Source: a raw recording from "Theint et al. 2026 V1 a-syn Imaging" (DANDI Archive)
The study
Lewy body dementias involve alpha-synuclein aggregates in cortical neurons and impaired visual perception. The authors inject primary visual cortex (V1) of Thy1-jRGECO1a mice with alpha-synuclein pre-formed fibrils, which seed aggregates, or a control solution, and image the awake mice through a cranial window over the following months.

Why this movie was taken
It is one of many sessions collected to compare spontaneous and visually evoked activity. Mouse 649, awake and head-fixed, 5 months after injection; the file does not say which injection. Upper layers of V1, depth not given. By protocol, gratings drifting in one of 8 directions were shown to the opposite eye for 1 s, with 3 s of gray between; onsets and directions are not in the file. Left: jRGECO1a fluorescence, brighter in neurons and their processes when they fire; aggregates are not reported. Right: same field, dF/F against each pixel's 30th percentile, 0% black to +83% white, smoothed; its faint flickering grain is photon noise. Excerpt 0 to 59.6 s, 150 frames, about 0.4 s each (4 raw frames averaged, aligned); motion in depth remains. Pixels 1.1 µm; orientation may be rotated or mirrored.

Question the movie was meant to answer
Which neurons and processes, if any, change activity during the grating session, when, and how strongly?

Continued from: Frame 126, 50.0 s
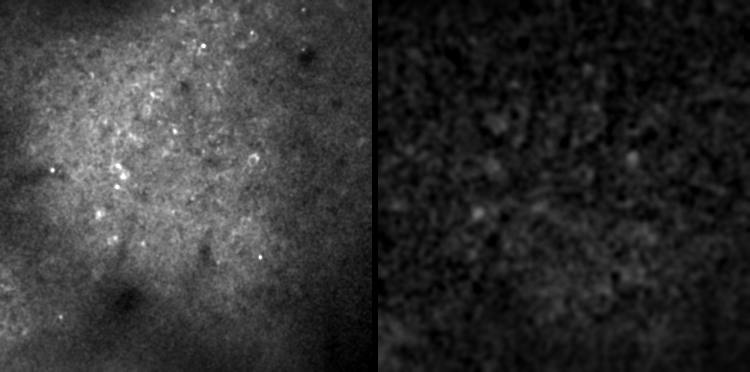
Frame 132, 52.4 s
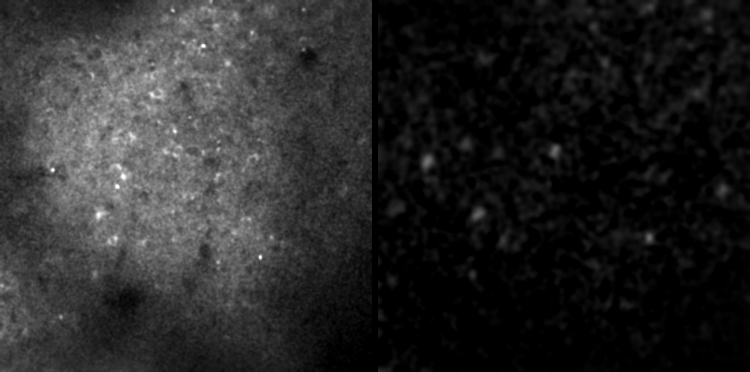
The small neighbour probably fires another burst. Weakly raised at 50.0 and 50.4 s, it brightens strongly by 50.8 s as neuropil lifts across the field, then peaks near the ceiling at 51.2 s and stays high at 51.6 s while neuropil sinks around it, favouring genuine firing. The bright neuron brightens only modestly, so the two again couple loosely. An oblique strand beside them at 50.8 s could be a dendrite, but it runs close to a thin vessel shadow and lasts one frame, so motion may create it.

Before this, the ring-shaped soma beyond the pair rises to over half at 50.4 s and is only weakly raised by 50.8 s, while the bright neuron is quiet. This comes 8 s after its 42.4 s rise and 12 s after its 38.4 s peak, again whole trial cycles. As its full ring appears and disappears with the signal, movement recurring with each trial rivals a brief visually driven burst.

The neighbour's burst nearly vanishes at 52.0 s as its body fades in the raw fluorescence, then returns weakly at 52.4 s. Motion therefore probably exaggerates that dip. A few scattered bodies rise moderately by then against low neuropil, so any remaining activity is sparse.

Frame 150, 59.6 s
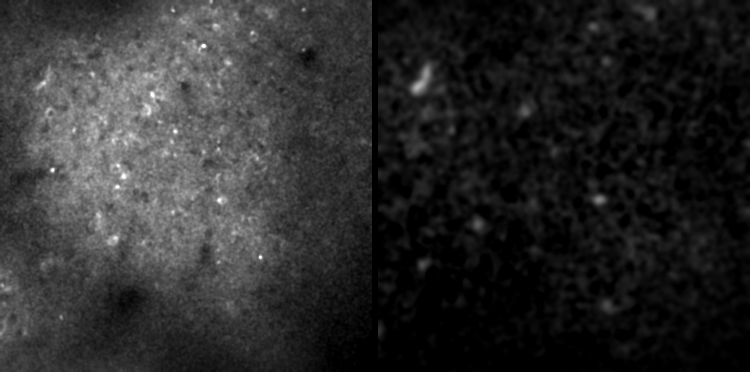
The pair fires in brief, separate bursts as activity passes through a few other cells. The small neighbour is strongly raised at 54.0 s, with the bright neuron weak. After a field-wide dip at 55.2 s, the bright neuron passes the ceiling at 55.6 s with its neighbour raised by about half, and both are low 0.4 s later. The bright neuron rises again, moderately, at 56.8 s. The section changes around 55.6 s, so refocusing may add to that jump.

A cell cut by the field border passes the ceiling at 55.2 s and flickers between weak and strong through 59.2 s. Repeated firing fits this, although sideways motion could also bring the cell in and out of view.

At 57.2 s a ring-shaped soma on the far side of the field is weakly to moderately raised. It fades from raw fluorescence by 58 s and its ring returns at 59.6 s, so focus probably contributes. At 58.4 and 58.8 s an upright process about 10 µm from the small neighbour's body is strongly raised, as at 26.4 s. A compact mid-field body peaks at 58.0 s and stays raised to 59.6 s.

At 59.6 s a curved process beyond the far ring-shaped soma is strongly raised, perhaps a dendrite with calcium along its length. Because it is also new in raw fluorescence, refocusing is a strong alternative. The excerpt supports sparse, changing activity, part of it recurring on the 4 s trial cycle.

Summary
Upper-layer V1 neurons, probably mostly pyramidal, take up calcium when they fire and then clear it, so jRGECO1a reports bursts as brief brightening. Firing here is sparse and moves between small groups. One bright neuron and a small neighbour dominate. Both are high at 0, 4.0, 6.0, 10.0, 11.2, 24.8, 32.4, 43.6, 46.4 and 55.6 s; the bright neuron is nearly alone at 17.6 s, and the neighbour at 22.0 s, from 48.4 to 51.6 s and at 54.0 s. A ring-shaped soma beyond the neighbour peaks at 18.4, 30.4, 38.4 and 50.4 s. Others take turns, including a body beside the large vessel shadow at 1.6, 13 and 28.8 s and an edge cell at 4.8 s. Depth motion blurs many onsets and falls.

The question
Partly. A minority of neurons change activity, in transients lasting from under one second to a few seconds. Several exceed the 83% ceiling, so their true peaks are unknown. The cells beside the vessel, at the edge (4.8 s) and touching the ring-shaped soma (8.8 s) brighten independently of the focal section and are the safest examples of firing. The pair is less safe: distant fine texture alone predicts much of its brightness (correlation about 0.75). Processes are weaker evidence still.

Part of the activity follows the 4 s trial cycle. The ring-shaped soma has its highest or joint-highest signal at the same point in all 15 cycles, from about 12% to over 83%, and neuropil lifts there by about 5% in 14. This fits a grating response of varying strength, as direction preference would give, but onsets and directions are unknown. The same section also recurs at that point, so stimulus-locked movement is a strong alternative. The bright neuron shows no such rhythm. Nothing can be assigned to aggregates.

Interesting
1. The 4 s rhythm. About half of the active spots here show it nominally, against almost none in this mouse's dark sessions at 3 and 4 months. The ring-shaped soma's ring is complete at 14.0 and 34.0 s with under 30% signal, so its larger peaks are probably partly genuine firing. Confidence is good for the rhythm, moderate for a visual cause. Stimulus times, a calcium-insensitive marker, pupil and running would separate vision from movement.

2. The pair's coupling. The cells correlate at 0.73, but only about 0.37 once brightness predictable from the section is removed. They may share some input, yet much of their apparent coupling is probably common motion. Confidence is moderate, since that texture may itself carry activity; depth-corrected traces would test it.

3. Several compact bright spots persist from 0 to 59.6 s, mostly with little dF/F, while ring-shaped somata come and go. They could be sensor trapped in lysosomes, reported for jRGECO1a by LAMP-1 staining (PMC4846379) and in Thy1 lines (PMC6181368), or lipofuscin or vertical dendrites. Their persistence is clear; their identity is a guess. Z-stacks and LAMP-1 staining could separate these.

